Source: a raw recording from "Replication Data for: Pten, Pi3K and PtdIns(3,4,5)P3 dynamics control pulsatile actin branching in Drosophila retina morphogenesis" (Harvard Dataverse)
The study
The authors film living Drosophila retinas (pupal, inferred; exact age not recorded) to study how Pten, Pi3K and the lipid PIP3 relate to actin and tissue shape. Pi3K makes PIP3 and Pten removes it. Wild-type eyes are compared with pten3, Pi3K21B and Rac1 Rac2 mutant eyes, Rac1 overexpression and Pi3K-CAAX clones.

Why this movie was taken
It is one of several PIP3-sensor recordings of pten3 mutant eyes (EGUF method), collected alongside wild-type and other genotypes. Single panel, face-on confocal view. Grey is tGPH, a GFP-tagged PH domain that reports PIP3; this channel identity is inferred, and the Shotgun::Cherry also listed is not in the file. In general, each ommatidium has four cone cells inside two primary pigment cells, surrounded by lattice cells and bristles. There are 60 frames, 60 s apart (0 to 59 min), being frames 10-69 of the acquisition; 0.117 µm per pixel is stated. No stimulus is recorded. Images were z-aligned, smoothed, projected, drift-corrected (black margins are padding) and downscaled, so depth is lost. The eye is curved and the slab thin: dark edges, changes in visible area or fading may reflect focus drift or bleaching.

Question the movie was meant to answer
In a pten3 mutant retina, where is the PIP3 sensor signal found, and does its level or distribution, or the shape of the cells, change over about an hour?

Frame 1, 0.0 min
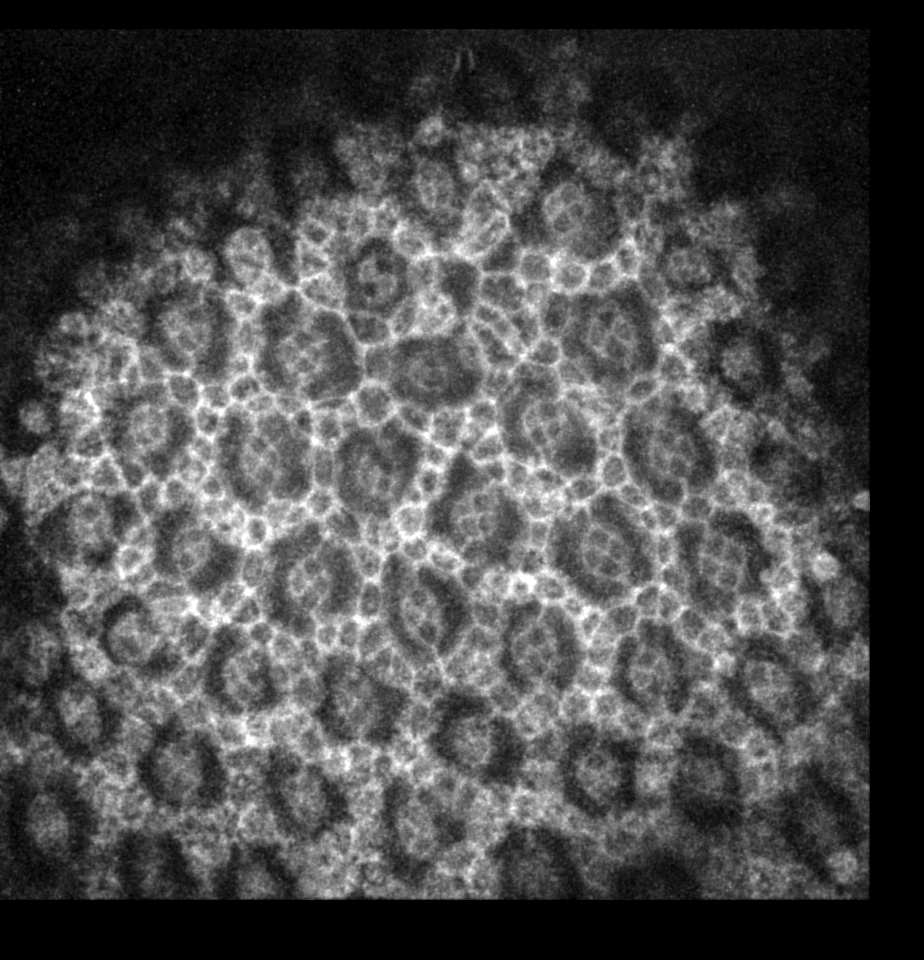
The pupal retina is an epithelium of repeating ommatidia, each with four cone cells enclosed by two primary pigment cells and separated from its neighbours by lattice cells and bristle groups. These cells must hold their junctions while actomyosin pulls on them. PIP3, made by Pi3K and removed by Pten, can recruit PH-domain proteins to the membrane, and in other systems it promotes Rac-driven actin assembly. Without Pten, PIP3 should be removed less effectively; the movie asks where its sensor, tGPH, sits and whether it or cell shape changes over an hour.

At the start, lattice cells carry the strongest tGPH signal, outlining their small, rounded profiles and peaking where several cells meet. Cone cells show weaker outlines in the ommatidial cores, while the broad primary pigment cells around them are dim inside. That suggests more PIP3 at lattice contacts, although closely packed membranes and uneven sensor abundance could contribute. Many ommatidia are separated by clusters or more than one row of small cells rather than a neat single-file lattice, which could reflect immaturity, the mutation or the section level. Toward the margins outlines dissolve into grainy signal, probably because the curved eye leaves the junctional plane. One frame cannot show whether PIP3 is elevated or pulsing.

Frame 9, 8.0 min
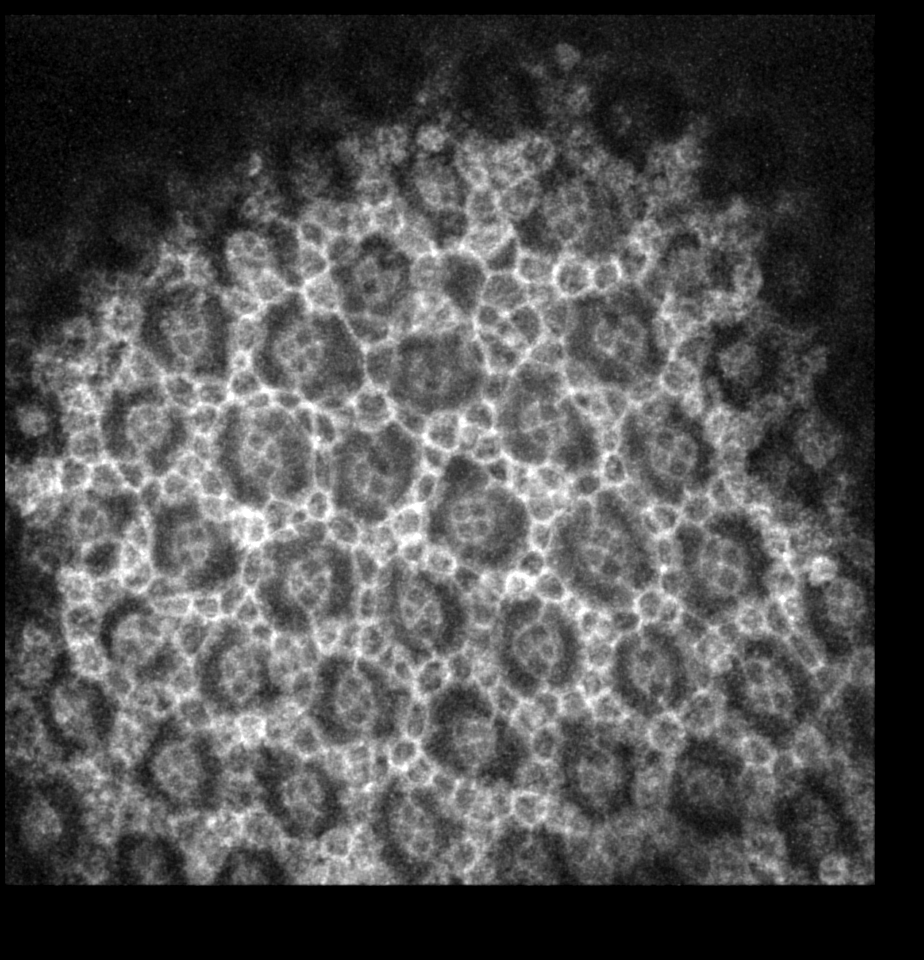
The retina holds its architecture over these eight minutes: cone-cell groups stay centred in their primary pigment cells, and I see no clear neighbour exchange or cell loss. tGPH keeps the same ranking, strongest around lattice cells, weaker on cone-cell contacts and low inside primary pigment cells. This persistence makes cell-type or membrane-packing differences more likely than a brief PIP3 burst as the source of the pattern.

Lattice cells in the lower half now show discrete, rounded outlines where the signal was grainy, while a cone-cell group near the upper edge has blurred. These opposite changes fit a shift of the curved epithelium through the focal plane better than a tissue-wide PIP3 rise. One small lattice cluster left of centre does brighten and stays bright for the last few minutes. Local PIP3 production could do this, perhaps as cells contract and their membranes crowd together, but sectioning at a slightly different level could too.

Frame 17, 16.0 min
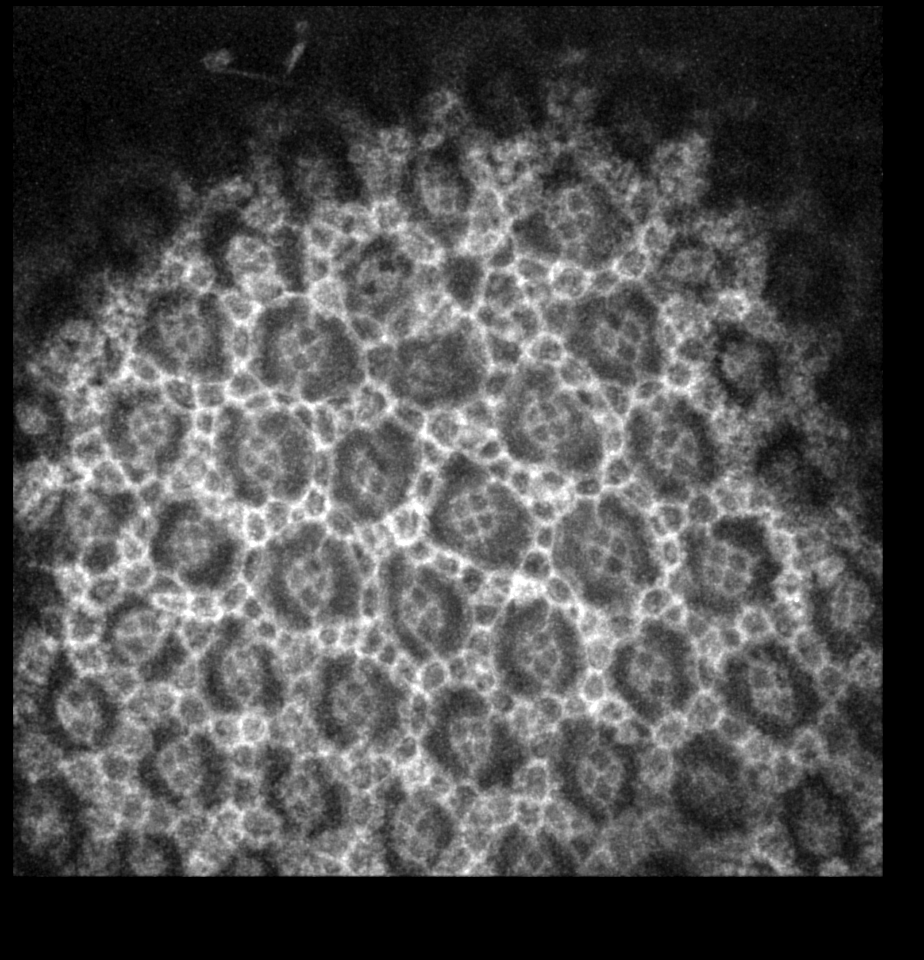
Lattice cells are changing size individually while the ommatidia around them hold still. The clearest case is a rounded lattice cell just left of centre, which widens by about a third between 4 and 12 min and is still wide at 16 min, with bright tGPH at its corners. Relaxation of its own actomyosin, or pulling by contracting neighbours, could do this.

The local brightening reported earlier has not lasted: the lattice cluster left of centre loses its filled-in glow from about 11 min, and by 16 min its cells appear as separate, ordinary outlines. Another cluster, between two ommatidia just below centre, is now the brightest. This waxing and waning would fit local PIP3 turnover, or membranes crowding and spreading as cells reshape. Neither is proven, because cone-cell outlines also sharpen nearby, so part of the change is probably sectioning level.

The ommatidial pattern itself holds, with cone-cell groups intact, primary pigment cells dim, and no clear neighbour exchange. Even without Pten, the lattice signal shows no sustained tissue-wide rise.

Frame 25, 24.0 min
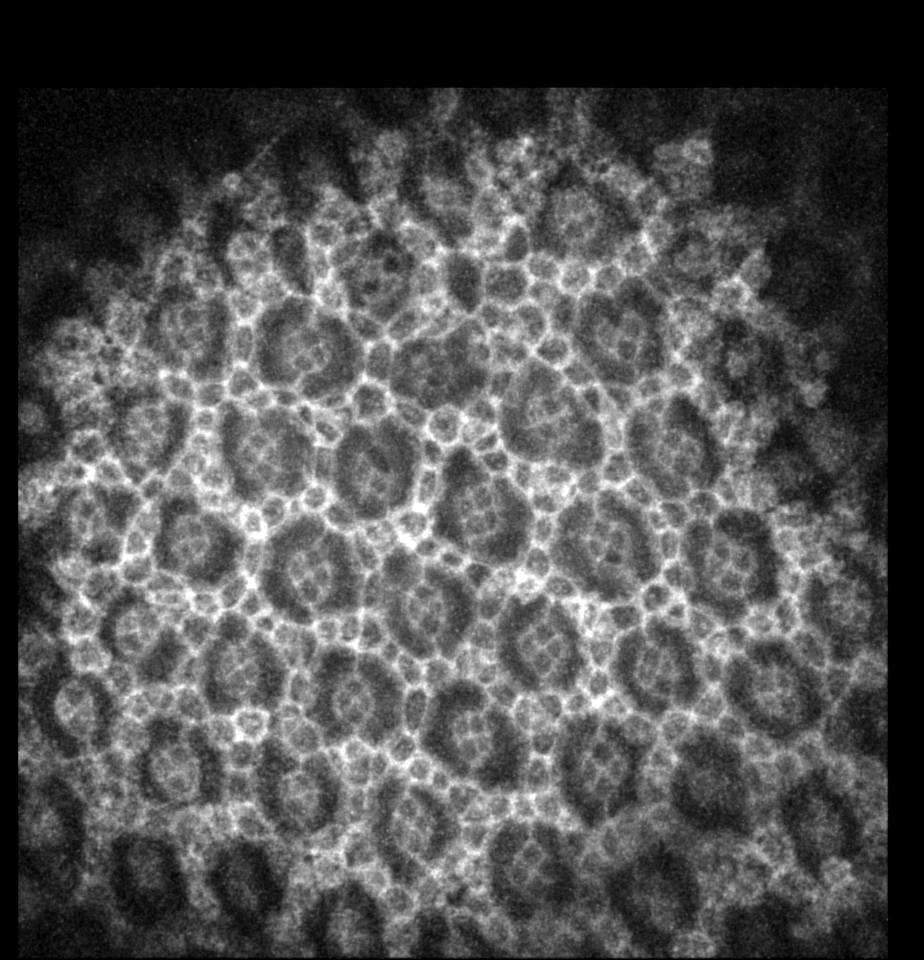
Lattice cells hold their new shapes or keep widening inside a stable ommatidial pattern. The rounded cell just left of centre stays near its widest, 11.6 to 12.7 µm², from 16 to 24 min; tGPH strengthens along its lower rim without real narrowing. Stronger rim signal at almost constant area is hard to explain by membrane crowding alone, so local PIP3 or folded membrane may contribute. The elongated cell directly above it, squeezed between two ommatidia, also stays open with a dim interior.

In the upper-centre lattice, a large cell widens by about a fifth over the same minutes. Such different behaviour among cells of one sheet is difficult to produce with a single focal shift, and probably reflects local differences in tension between cells.

The cluster below centre is still among the brightest, and the cluster left of centre that had dimmed brightens again from about 21 min, so local enrichment can return at one site. Cone-cell groups remain intact and primary pigment cells dim, with no sustained tissue-wide rise. The dim ommatidia newly included at the lower edge follow a field shift and do not indicate lower PIP3.

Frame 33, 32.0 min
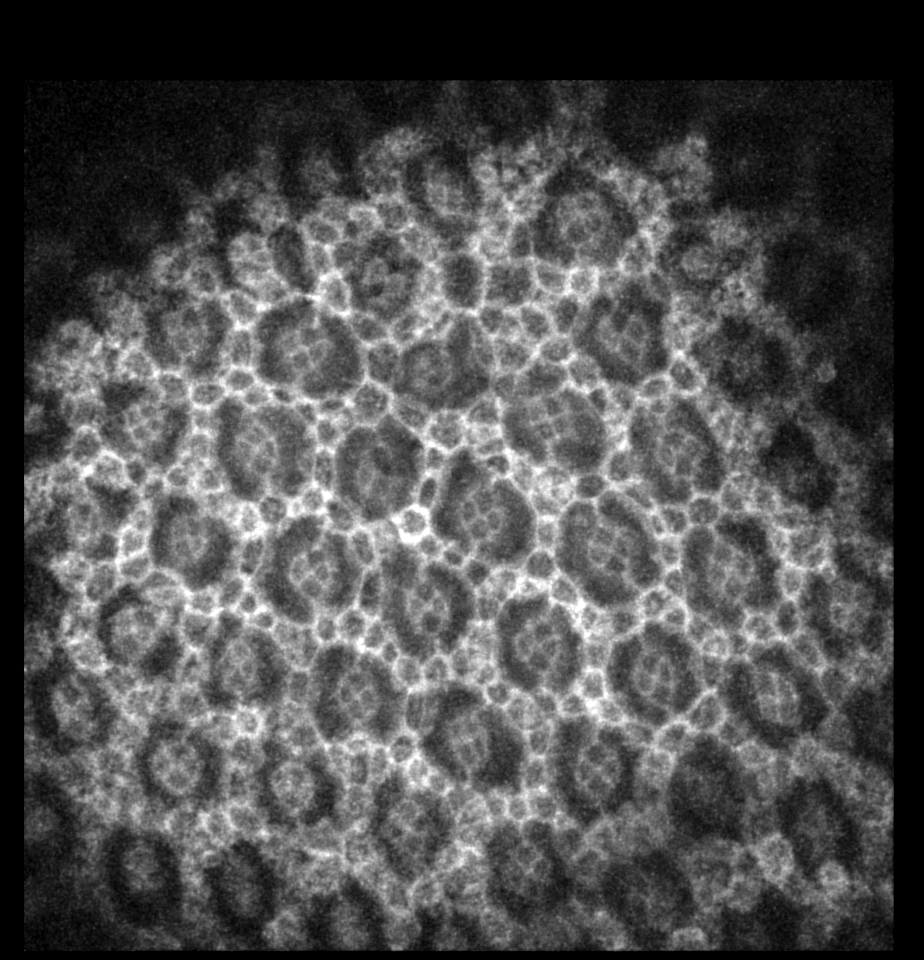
The rounded lattice cell just left of centre now contracts, while others in the same sheet expand. It loses about a fifth of its area between 24 and 28 min and its interior fills with tGPH at 27 to 30 min. By 31 to 32 min the interior clears to a bright-rimmed ring, but the cell has hardly widened, so the signal moved back to the rim before the shape recovered. Filling without a matching area change means the signal is not a simple readout of size; membrane folds rising into the section or PIP3 turnover could both do it.

Over the same minutes a lattice cell below and right of centre widens by more than a quarter, as does a large one in the upper-centre lattice. Opposite changes favour local forces, probably actomyosin, over focus. Lower left, a lattice cell keeps its ring-like outline until about 29 min, then looks filled with tGPH by 31 to 32 min, though its surroundings also turn grainier.

The bright cluster below centre has resolved into separate outlines, so this local enrichment was transient too. I see no clear neighbour exchange or sustained tissue-wide rise: losing Pten has not locked these cells into one visible state.

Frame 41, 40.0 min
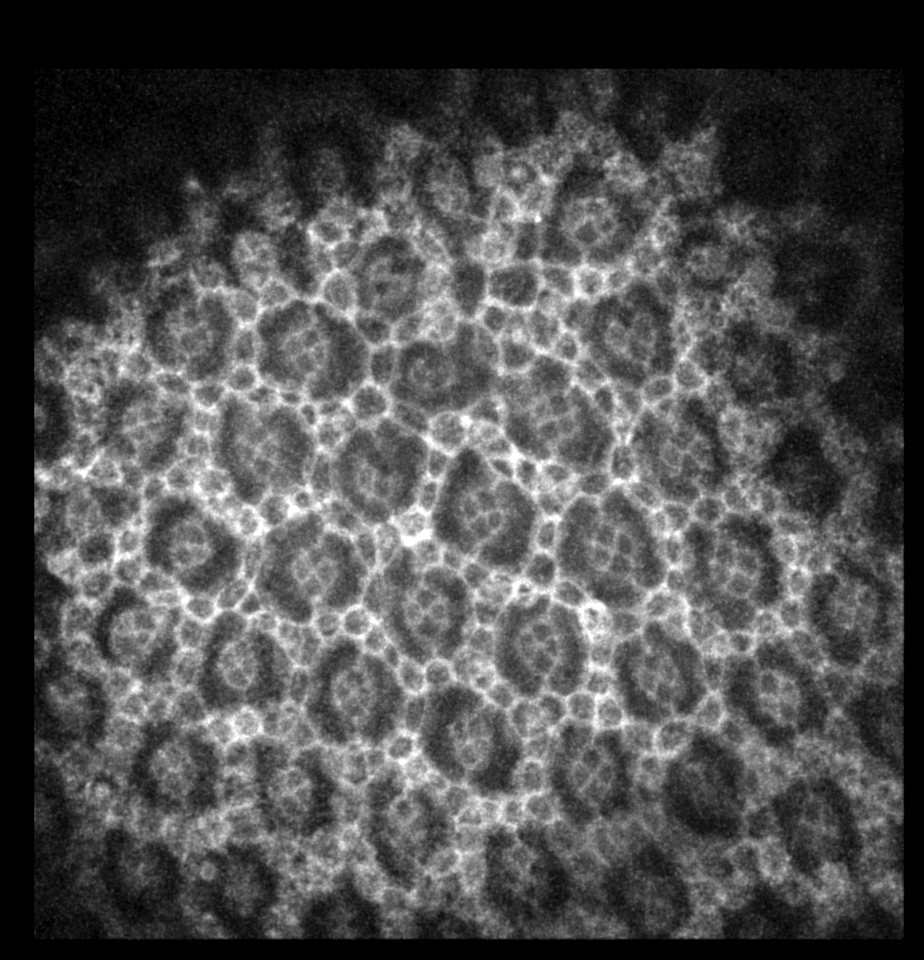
Lattice cells go on changing shape individually, now by smaller amounts. The rounded cell just left of centre keeps an open ring and widens by about a tenth to 37 min, then gives that back and its tGPH interior fills in by 39 to 40 min. This small swing fits reversible pulsing, probably by actomyosin, better than a one-way collapse, though it is too slight to call a full contraction cycle. The filling again accompanies narrowing, so PIP3 production and membrane crowding remain hard to separate.

The lower-left cell that looked filled at 32 min dims by 35 min, shows a ring at 36 min and is bright again by 37 to 39 min. This quick reversal weakens any claim of sustained local enrichment, and focus may contribute. A small lattice cell right of centre becomes strongly rimmed by 40 min, while one above and to its left keeps widening.

Cone-cell groups and dim primary pigment cells persist, with no clear neighbour exchange. Without Pten, PIP3-sensor signal still fluctuates locally rather than climbing across the tissue.

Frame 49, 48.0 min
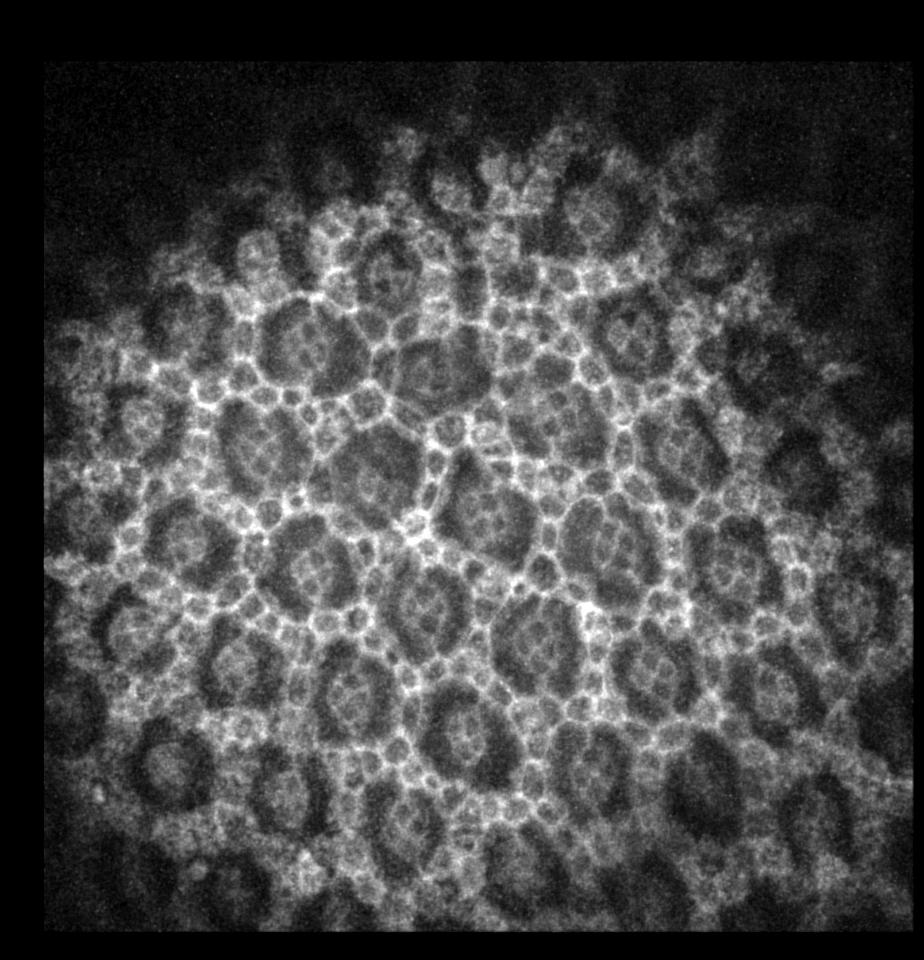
Neighbouring lattice cells are still contracting and relaxing out of phase. The repeatedly pulsing cell just left of centre did not narrow smoothly: it shows a small, bright-rimmed opening at 41 to 43 min, fills in from 44 min, and is a compact, star-like bright spot by 47 to 48 min. The strongly rimmed cell right of centre also becomes compact and filled, while a lattice cell between them opens into a larger profile with a dim interior. Such opposite changes favour local actomyosin pulsing. They also show tGPH concentrating as area shrinks, which membrane crowding could explain without extra PIP3.

The bright lattice pair at lower left keeps its signal until about 47 min and looks more diffuse at 48 min, too late to call it a lasting loss. Signal near the upper margin weakens, probably through focus or bleaching. Ommatidial cores stay in place, with no clear neighbour exchange; pten3 lattice cells still change shape reversibly without tissue-wide PIP3-sensor gain.

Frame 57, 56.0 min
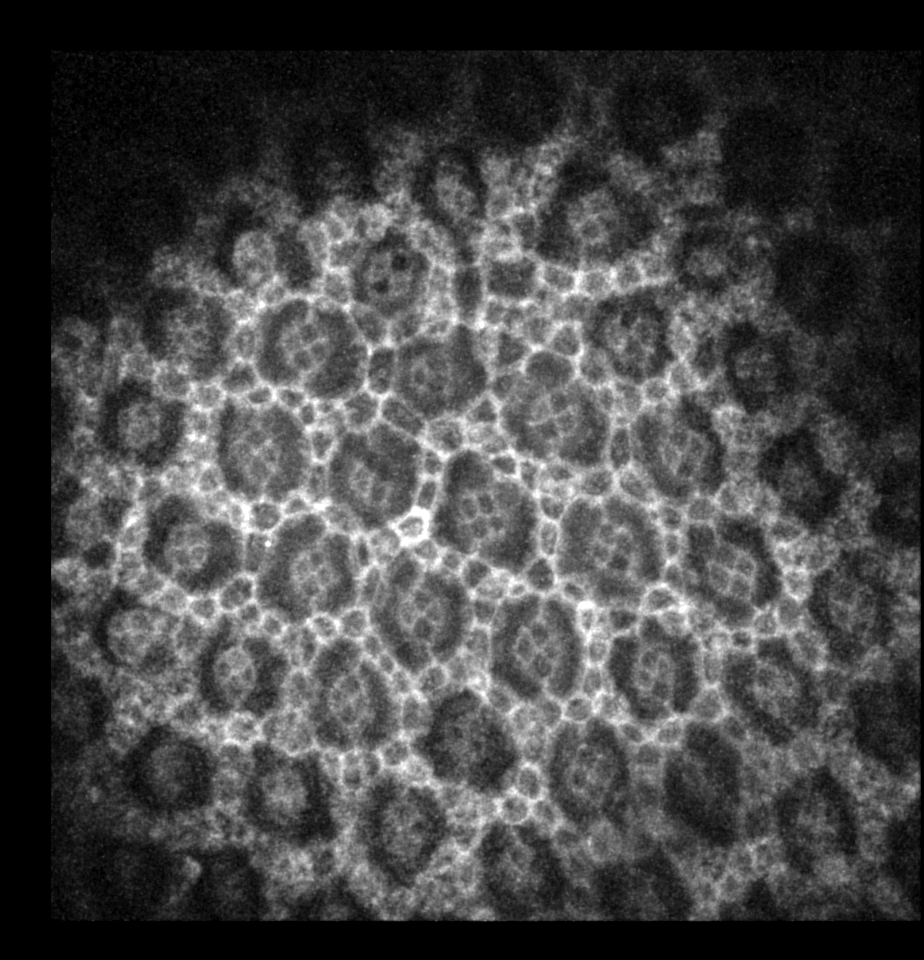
The repeatedly changing lattice cell just left of centre is relaxing again. It is smallest at 49 to 50 min, filled with tGPH, then widens by about a fifth to a clear, bright-rimmed opening by 55 to 56 min. The compact cell right of centre also regains a small opening. Over the same minutes the lattice cell between them, which had been widening, loses nearly a fifth of its area. One cell narrowing as another opens in the same sheet strengthens the case for local pulsing, probably by actomyosin, over focus or progressive collapse. tGPH stays strong on the reopened cell's rim, so crowding at minimum area cannot be its only source; sustained PIP3 or membrane folding could contribute.

The bright lattice pair at lower left is still enriched at 56 min, so its diffuse look at 48 min was not a lasting loss. Cone-cell outlines blur in one lower ommatidium but sharpen in others, most likely a change in section level.

Primary pigment cells stay dim, and I see no clear neighbour exchange. In this pten3 retina, tGPH remains lattice-rich and fluctuates locally without a sustained tissue-wide rise; brightness cannot be compared between recordings, so this film alone cannot say whether PIP3 is elevated.

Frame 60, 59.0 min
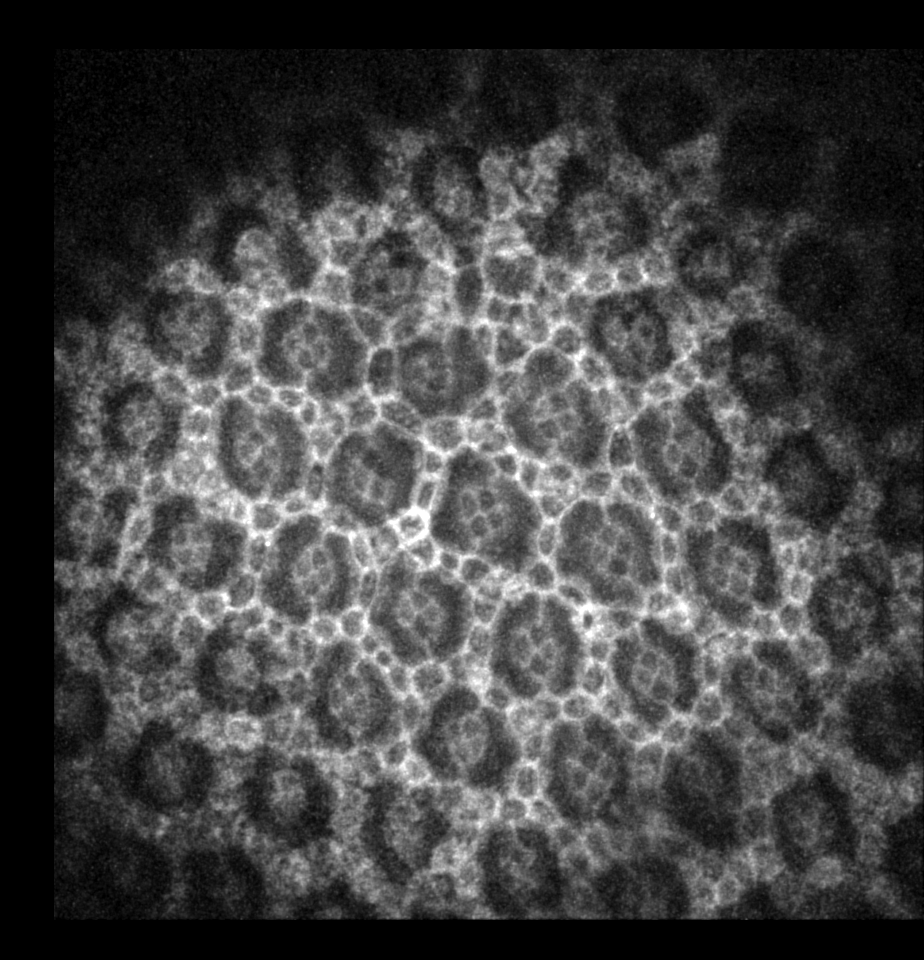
Lattice cells are still changing shape individually as the recording ends. The repeatedly changing cell just left of centre keeps relaxing: its opening is slightly larger at 59 min than at 56, with a strongly tGPH-labelled rim throughout. The lattice cell directly above it, squeezed between two ommatidia, keeps a long, narrow profile with little change in area. The cell below and right of centre that was widest near 46 min goes on narrowing, still out of step with the reopening one. Right of centre, the formerly compact cell now has a small dark opening. The lower-left pair forms a sharp ring at 57 min and looks broader and fainter by 59 min, possibly through focus, which also seems to restore cone-cell outlines in a lower ommatidium.

Over the hour, pten3 lattice cells keep the strongest tGPH signal, which fluctuates locally as they reshape without a sustained tissue-wide rise or clear neighbour exchange. Actomyosin pulsing is the likely driver, but without an actin or myosin marker, and with membrane crowding unresolved, this movie cannot show that PIP3 causes it.

